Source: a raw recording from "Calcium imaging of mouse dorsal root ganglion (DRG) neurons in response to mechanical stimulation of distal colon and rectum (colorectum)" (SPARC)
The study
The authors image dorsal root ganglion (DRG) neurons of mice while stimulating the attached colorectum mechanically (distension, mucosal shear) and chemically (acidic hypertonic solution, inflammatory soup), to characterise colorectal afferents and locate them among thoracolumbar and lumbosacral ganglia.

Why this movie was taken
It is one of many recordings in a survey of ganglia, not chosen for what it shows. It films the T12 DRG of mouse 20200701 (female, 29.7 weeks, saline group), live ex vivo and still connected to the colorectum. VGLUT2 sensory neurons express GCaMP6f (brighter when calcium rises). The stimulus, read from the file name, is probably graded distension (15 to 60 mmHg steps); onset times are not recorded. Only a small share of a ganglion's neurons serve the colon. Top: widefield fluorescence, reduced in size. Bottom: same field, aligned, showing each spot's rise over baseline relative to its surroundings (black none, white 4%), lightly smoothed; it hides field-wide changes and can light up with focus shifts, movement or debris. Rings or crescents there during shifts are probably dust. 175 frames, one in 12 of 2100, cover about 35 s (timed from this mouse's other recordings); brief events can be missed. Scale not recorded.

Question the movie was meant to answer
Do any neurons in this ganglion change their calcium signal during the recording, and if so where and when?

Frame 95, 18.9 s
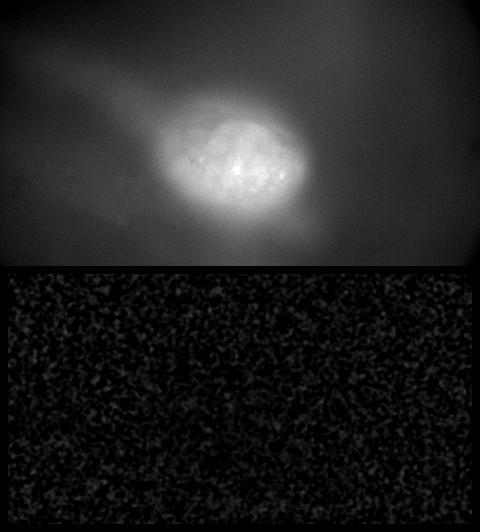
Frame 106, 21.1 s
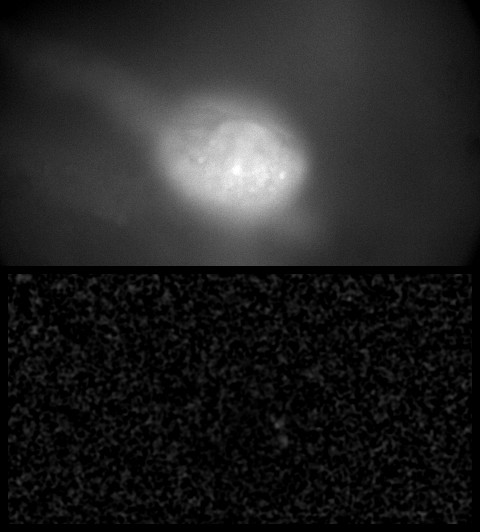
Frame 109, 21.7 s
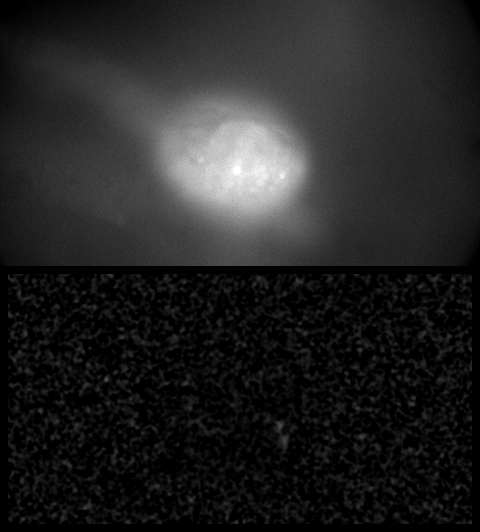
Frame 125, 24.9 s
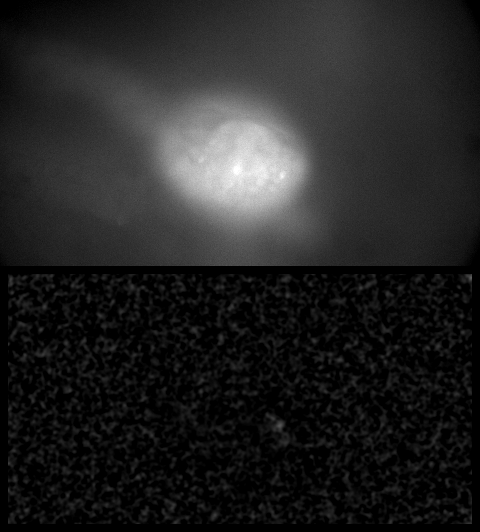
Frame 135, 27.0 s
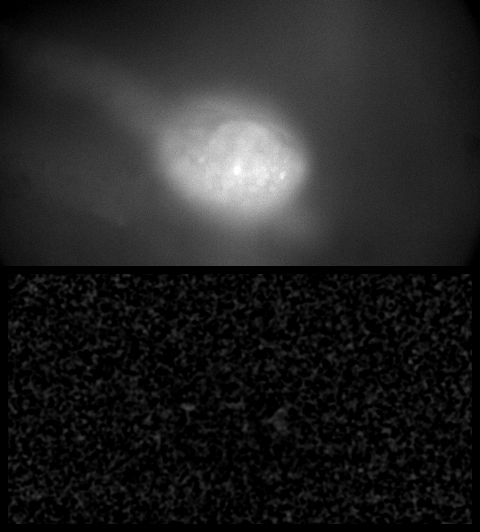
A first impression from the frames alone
A neuron climbs slowly to a calcium plateau lasting several seconds. Seen: a faint rise from about 18.3 s becomes a cell-sized spot by 20.1 s, stays near 1% with small ups and downs to about 26.6 s, and fades by about 31 s, while other small somata keep their contrast. Known: a single-spike GCaMP6f transient should mostly be over well before then. Inference: slow maintained firing, as in a slowly adapting afferent, or prolonged calcium entry or slow clearance. The summary records a slow rise at nearly the same place in this mouse's other T12 recording, so this may be one reproducibly active cell, or a fixed optical artefact.

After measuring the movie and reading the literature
One gut-ganglion neuron glows slowly for ten seconds
In a mouse sensory ganglion still attached to the colon, one cell-sized spot brightened by about 1% over three seconds, stayed bright for several more and faded, and a weaker slow event occurred at the same place, but about 12 seconds earlier, in the one other recording of that ganglion.

Three tests that the strong reading needs could not be run: a full-rate trace to see spikes, a pressure record, and imaging at other depths. So what follows is one event at one site, with its cause untested.

A dorsal root ganglion holds many sensory cell bodies, few of which serve the colon. The first reader saw one climb slowly to a calcium plateau. The rise is there. In the upper, unsmoothed panel a cell-sized spot begins to brighten at about 17 s, takes about 3 s to reach 1.1-1.3%, holds until about 25 s and decays with a time constant of about 3 s. Comparing only frames with the tissue in the same position gives +1.08%; 0 of 100 non-overlapping positions and 0 of 32 other somata match it. It is a single positive blob. An apparent 2% contrast rise that hinted at refocusing came from the active neighbour in the measuring box; without active sites the change is within noise, and correcting for it leaves 1.09-1.13%. The reported 'ups and downs' are no larger than baseline noise, and the site is not a distinct soma in the mean image.

One action potential gives a transient of about 1.3 s in this preparation, and single-transient models fit badly. Continued firing with unresolved spikes is the simplest inference.

The other T12 recording also shows a slow event here, +0.70% at 7-16 s, though only 5 frames could be position-matched. The tissue lies within about a pixel, so tissue and camera coordinates cannot be separated in this mouse; the same pixels are quiet in another mouse with the same fixed pattern. Shared sensor pattern suggests successive runs at different focus. Tissue motion in the two runs coincides within about 0.2 s, but the events are about 12 s apart, and each window is flat in the other run. Either one neuron is not locked to a pressure step, or two neurons stacked in depth each follow their own. This counts against a simple repeatable slowly adapting response, and the data cannot choose. The lower neighbour, at 20.5-25.5 s, fits the last step seen in another mouse's distension movie, as an ordinary response would.

The source papers describe fused multi-second distension signals and summation above 0.5 Hz, so a plateau as such is a known kind. Left as new is the 12 s difference in timing at one site, from one pair of recordings. To decide: full-rate traces, the pressure record, and repeated distensions at one focus.

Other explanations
1) Two different neurons stacked in depth, each tied to its own pressure step: about 40% as an account of the repeat. For: different focus, different time, and neither run shows the other's event. Compatible with a real plateau. Not testable without depth.
2) Slow calcium clearance after a short burst: about 15%. For: fall tau 3.2 s. Against: a 3.3 s rise and about 5 s flat top need continuing entry.
3) Focus or tilt change: about 4%, lowered from 8% after a check. For: a local tilt under this one site cannot be excluded. Against: corrected contrast within noise, regression leaves 1.09-1.13%, change in 32 somata correlates only weakly with their contrast (r 0.25), and the site is not a bright soma.
4) Dust or fixed optics: about 3%. For: fixed rings exist, the nearest about 20 px away; tissue hardly moved between recordings, so tissue and camera coordinates are not separated in this mouse. Against: nothing at these pixels in 20200624; the two runs share motion but not event time.
5) Non-neuronal signal: under 3%, since GCaMP6f is VGLUT2-driven (established).

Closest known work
Nearest, opened: PMC7991386. Same lab, mouse line, ganglion level and distension; fused responses under distension, 1.31 s single transients. What is left as new: one slow, weak event whose timing differs between two runs of the same ganglion by about 12 s; in the parts read, no such event is described.
PMC6513768 (opened): same approach in L5-S1; summation above 0.5 Hz, return to baseline in 1-2 s, few spikes at threshold. Differs: other ganglia, no such cell discussed in the parts read.
PMC6288476, PMC4983623, PMC6709205 and PMC5106201: search hits only, not opened; the first two concern colonic afferents, the last two GCaMP in DRG neurons. Not tested against this finding.

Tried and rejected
Simultaneous two-plane recording (suggested by the paper and by matching slow motion): disfavoured by the shared camera pattern, different frame-to-frame jumps and sites silent in the other movie. Spike-like steps: none beyond noise at 5 frames/s. Local-contrast measure of a check: contaminated by the lower neighbour, replaced in a check. A cruder correction with outlier clipping gave smaller means, 0.65% over 19-27 s and 0.29% for the Lyr1 event, because it treats part of the event as baseline. Cross-talk from the lower site: kept out of the reference ring, different time course. First duration list for 20200917 used the wrong panel layout, redone in a check. Could the preparation of the movie have made it? The lower panel is smoothed and rectified, so I did not rely on it; I used single frames of the upper panel, which is reduced in size and 8-bit. Keeping 1 frame in 12 cannot stretch a local event to 10 s, and flicker aliased by it would be shared and cancel in the ratio; it does hide single spikes. Widefield blur could merge stacked cells. Cannot be run: pressure trace, full rate, other depths, scale.

